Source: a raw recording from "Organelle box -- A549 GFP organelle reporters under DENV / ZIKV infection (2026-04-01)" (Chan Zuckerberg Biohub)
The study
Live A549 human lung adenocarcinoma cells, each well carrying one GFP-tagged organelle marker (SEC61B, TOMM20, EEA1 or CLTA), were imaged in 3D on a spinning-disk confocal, uninfected or after Dengue or Zika virus was added, two replicate wells per condition.

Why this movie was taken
It is one of many fields collected to follow organelles and cell shape over time in infected and uninfected wells; nobody chose it for what it shows. This is a Zika virus well (B6). Left: GFP-tagged TOMM20, a marker for the mitochondrial outer membrane, as a maximum projection that may not span the whole cell depth, gamma 0.7, brightest parts may saturate. Right: label-free phase of the same field, one plane. No channel reports which cells are infected. Four frames, at 0, 6, 12 and 18 h after the first; filming began a few hours after virus was added, exact delay and dose not given. 0.352 µm per pixel. Cells can move, divide or detach unseen between frames. Bleaching, drift and focus are not corrected. Fields of one well may overlap and are not independent replicates.

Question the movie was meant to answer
Do the distribution, shape or brightness of the mitochondrial marker, and the number and appearance of the cells, change over 18 h in a Zika virus well, and if so how?

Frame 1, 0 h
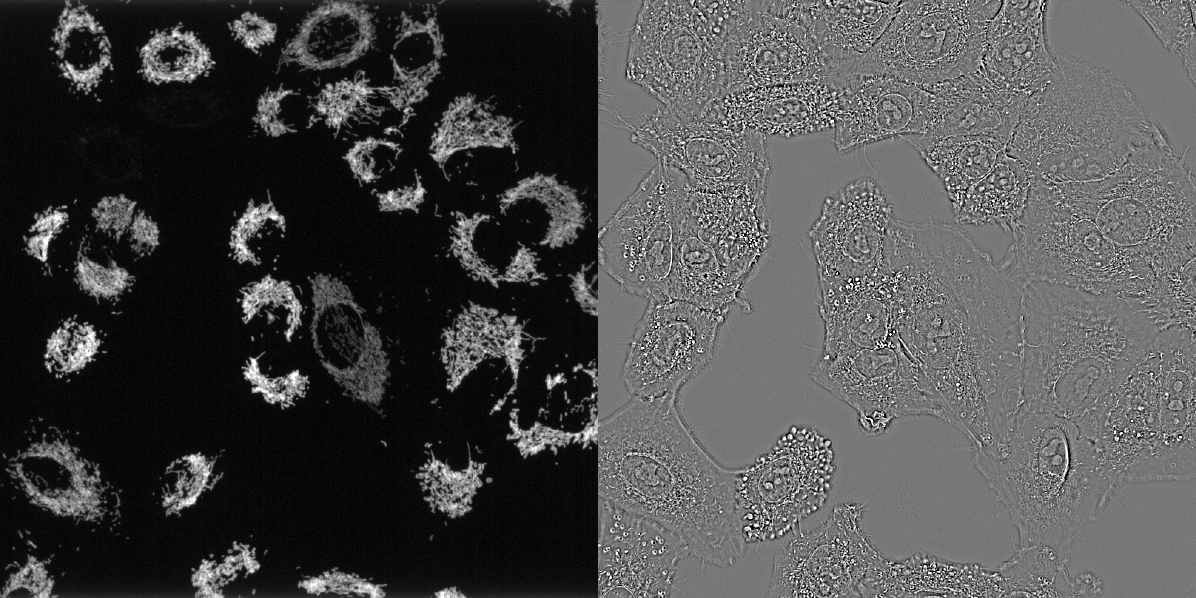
A549 cells, an epithelial line derived from human lung adenocarcinoma, grow here as flat, contacting islands with bare substrate between them. TOMM20 is a receptor of the import complex in the mitochondrial outer membrane, so its GFP tag outlines the whole organelle. Mitochondria normally ride on microtubules and keep fusing and dividing, and the balance sets whether they form networks or fragments. Zika virus replicates on remodelled ER membranes near the nucleus, which touch mitochondria. Other studies report altered mitochondrial shape and blunted innate signalling from mitochondria during flavivirus infection, and often cell death later. The experiment asks whether such changes emerge here.

At this point most cells look intact: they are spread, with clear nuclear outlines and nucleoli. Their mitochondria are mostly short to medium tubules, networked in places, gathered around the nucleus as rings or one-sided crescents and leaving the thin lamellae nearly empty. Crescents may reflect ordinary polarity or early viral remodelling; without an infection marker or an earlier frame, I cannot tell. A few cells carry a much dimmer marker, one with a fine, dense network, probably from uneven transgene expression. Many cells hold refractile granules, perhaps lipid droplets or lamellar bodies, densest in one compact cell at an island's edge.

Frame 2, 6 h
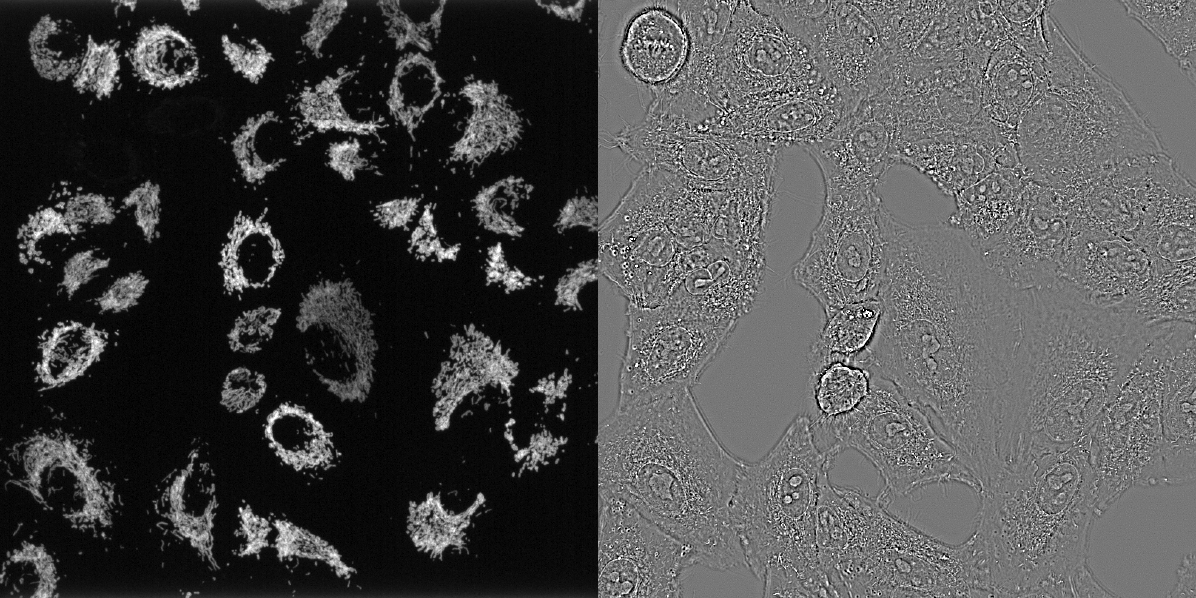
The population is still growing and moving, with no sign yet of virus-driven damage. One cell has rounded up for mitosis, about 24 µm across, with its chromosomes lined up as a metaphase plate. Its mitochondria are packed mostly around one side, leaving the plate and spindle region clear. Two small, compact neighbours in the central island share nearly equal, fairly dim TOMM20 signal. With the ringed cell that has moved into the gap beside them, they stand where two cells were, so they are probably daughters still respreading. Early death could also round cells, but their mitochondria remain tubular. In the left island another division has passed unseen: one nucleus with one mitochondrial crescent has become two small touching nuclei, each with its mitochondria on the outer side. More cells now occupy the field and parts of the gaps have closed, through division and spreading.

The granule-packed cell has apparently flattened and joined its neighbours, with far fewer refractile granules. Focus may explain some of this loss, but it argues against that cell having been dying.

The dim cell's mitochondria have shifted from a ring to a one-sided cap, while the cell at the tip of the central island goes from a crescent to a full ring. Crescents therefore look like changeable polarity, weakening the viral reading. Tubules persist, with no field-wide fragmentation or dimming.

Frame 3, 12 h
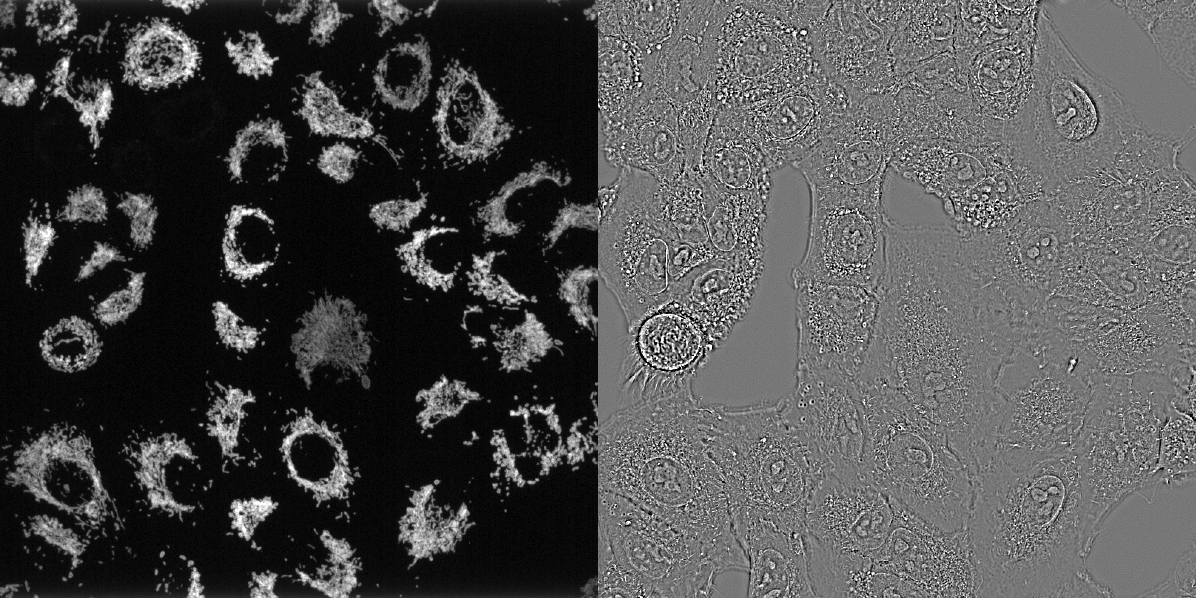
The population is still proliferating and spreading, with no obvious virus-driven death at 12 h. The metaphase cell is no longer rounded, so it has probably divided. A cell in the left island has newly rounded, held by retraction fibres to its former footprint; its mitochondria form a ring around a clear centre crossed by one thin tubule. It is probably in early mitosis, with organelles kept out of the chromosome region, although no chromosome plate is clear. The two compact neighbours have flattened into the island, supporting the reading that they were respreading daughters. Cells have also closed the two small lower gaps.

Mitochondrial layout keeps changing both ways: the dim cell's network stays capped on one side of its nucleus, while a large cell bordering the upper gap goes from a one-sided mass to a ring. Tubules persist, but several cells now show more short, rounded or ring-like profiles, and the dim cell has one swollen oval body, about 3 by 5 µm, outlined by TOMM20. Separately resolved mitochondria are slightly less elongated on average than at 6 h. An uninfected field of the same experiment shows a similar change over this interval, so crowding, time in culture or imaging explains it at least as well as infection. Refractile granules are prominent in some cells beside gaps, perhaps lipid droplets or vacuoles.

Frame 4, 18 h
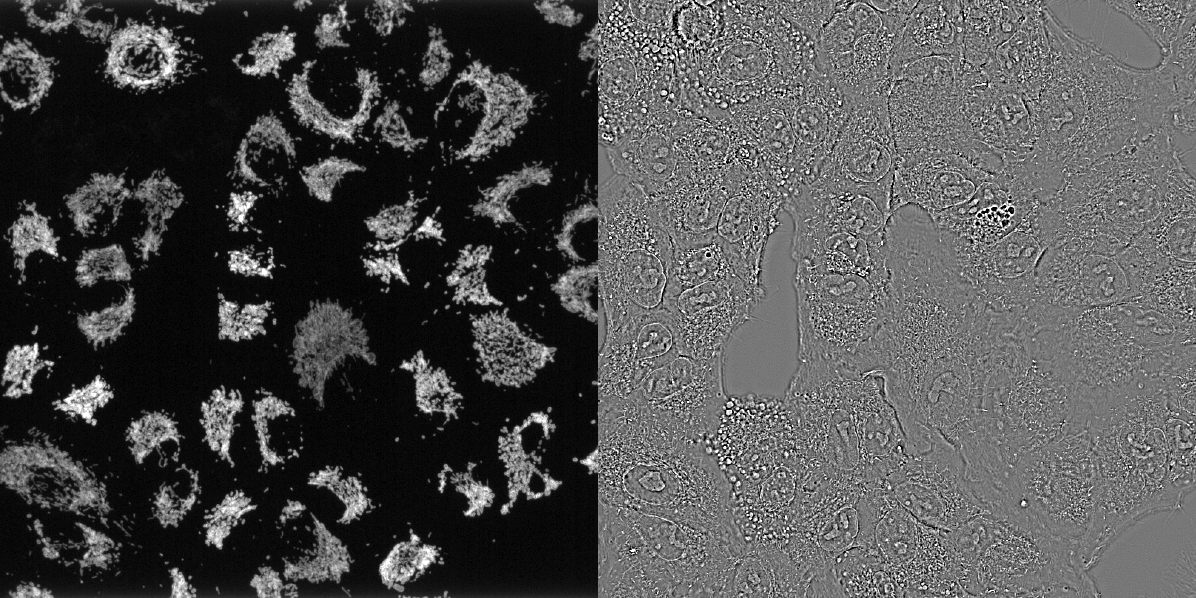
The population is still dividing and crowding, and nothing in this interval sets it apart from uninfected growth. The rounded cell of the left island is gone; two compact, similarly bright cells flank its site, their nuclei adjacent and their mitochondria on the far sides, so it was probably mitotic. Beside the central gap, three small cells replace two, suggesting another unseen division. The gaps keep shrinking, and the small one above the dim cell is nearly closed. The large cell whose mitochondria formed a ring has returned to a one-sided mass, so that layout is reversible.

Mitochondria look slightly shorter and rounder in many cells, with fewer long tubules. The dim cell keeps its fine network, but swollen ends stud its margin. Fission outpacing fusion, or mild swelling, could produce this; an uninfected field also ends with less elongated mitochondria, so it is not evidence of infection. TOMM20 shows no general loss.

Refractile granules now pack one group of cells at an island's edge and the cells below the central gap, where the granule-packed cell stood at 0 h. A dense cluster in a cell beside the nearly closed gap has reversed contrast, suggesting a different height or vacuole-like content. Zika can cause ER-derived vacuoles (PMC6971992), but granule-rich cells also occur in uninfected wells. A small rounded cell, about 15 µm across, has appeared among the granular cells. It retains a TOMM20-labelled mitochondrial network, so it could be a recent daughter or an early dying cell; widespread death is absent.

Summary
These A549 cells behave as a growing epithelial sheet while their mitochondria keep reorganising, probably by motor transport, fission and fusion. At 0 h they form islands, with TOMM20-marked tubules in perinuclear rings or crescents. By 6 h one cell is in metaphase, its mitochondria packed to one side of the spindle region; two compact neighbours, probably daughters, are respreading, and a left-island cell has divided unseen. Another cell rounds up at 12 h and is replaced by a probable pair at 18 h. TOMM20-positive profiles rise from roughly 33 to 50 by eye, counting cells cut by the edge, and the area they cover grows from 18 to 25% of the field. Bare substrate falls from about a quarter to roughly a twentieth. Rings and crescents interconvert throughout. Mitochondria become slightly shorter and rounder, while TOMM20 brightness per labelled area holds. Refractile granules fall in one cell by 6 h, then crowd several others by 18 h. No wave of death appears. One small cell rounded at 18 h keeps its TOMM20 network and remains unexplained.

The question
The movie answers partly. Cell number rises and gaps close, and most cells stay spread. Mitochondrial distribution changes cell by cell, without a consistent collapse around nuclei. Among separately resolved mitochondria, nearly round ones rise from 25 to 33% and mean aspect ratio falls from 2.7 to 2.4; these measures separate visibly tubular and fragmented cells only weakly. Mean TOMM20 signal within labelled areas changes by about 3%, with little saturation. An uninfected field of the same experiment changes similarly: round mitochondria 25 to 30%, aspect ratio 3.1 to 2.4, labelled area 18 to 28%, brightness steady. Granular texture in phase also rises at least as much in two uninfected fields. So nothing here is distinguishable from ordinary growth, although single fields are a thin comparison. Infected cells are unidentified, and filming began after virus was added. Slow or sparse infection remains possible: in another study of A549 cells given Zika at about one infectious unit per cell, signs of rounding began only near 24 h (PMC9431523).

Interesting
1. Granules collect in individual cells while neighbours stay fairly clear, and they seem reversible: the site of the granule-packed cell at 0 h is nearly clear at 6 h and packed again at 18 h. They could be lipid droplets, lamellar bodies or vacuoles, made more visible when a cell thickens. Granule-rich cells also occur without virus, and Zika reduced lipid droplets in other human cells (PMC7381349), so viral droplet build-up is not the obvious reading. Lipid, lysosome and viral envelope or NS3 staining at 18 h, in infected and uninfected wells, would separate these.

2. One large cell beside the central gap keeps dim TOMM20 and a fine, dense network for 18 h without visibly dividing, and swollen profiles appear at its margin from 12 h. Low transgene dose, a flatter shape or a senescent or polyploid state could explain it; high TOMM20-GFP might even thicken mitochondria elsewhere. This is one cell, so confidence is low. Endogenous TOMM20 and DNA staining across expression levels would test it.

3. Probable daughters in the left island at 6 h and again at 18 h hold mitochondria on their far sides, suggesting that division resets polarity and creates some crescents. Confidence is moderate, because neither division was seen. Viral remodelling can also be one-sided: Zika replication vesicles gather on one side of A549 nuclei, and in the related West Nile infection mitochondria condense with them by 30 h (PMC13288479). Crescents here are present at 0 h, revert to rings and also occur in an uninfected field, which favours polarity. Imaging every few minutes with centrosome and NS3 markers would test it.

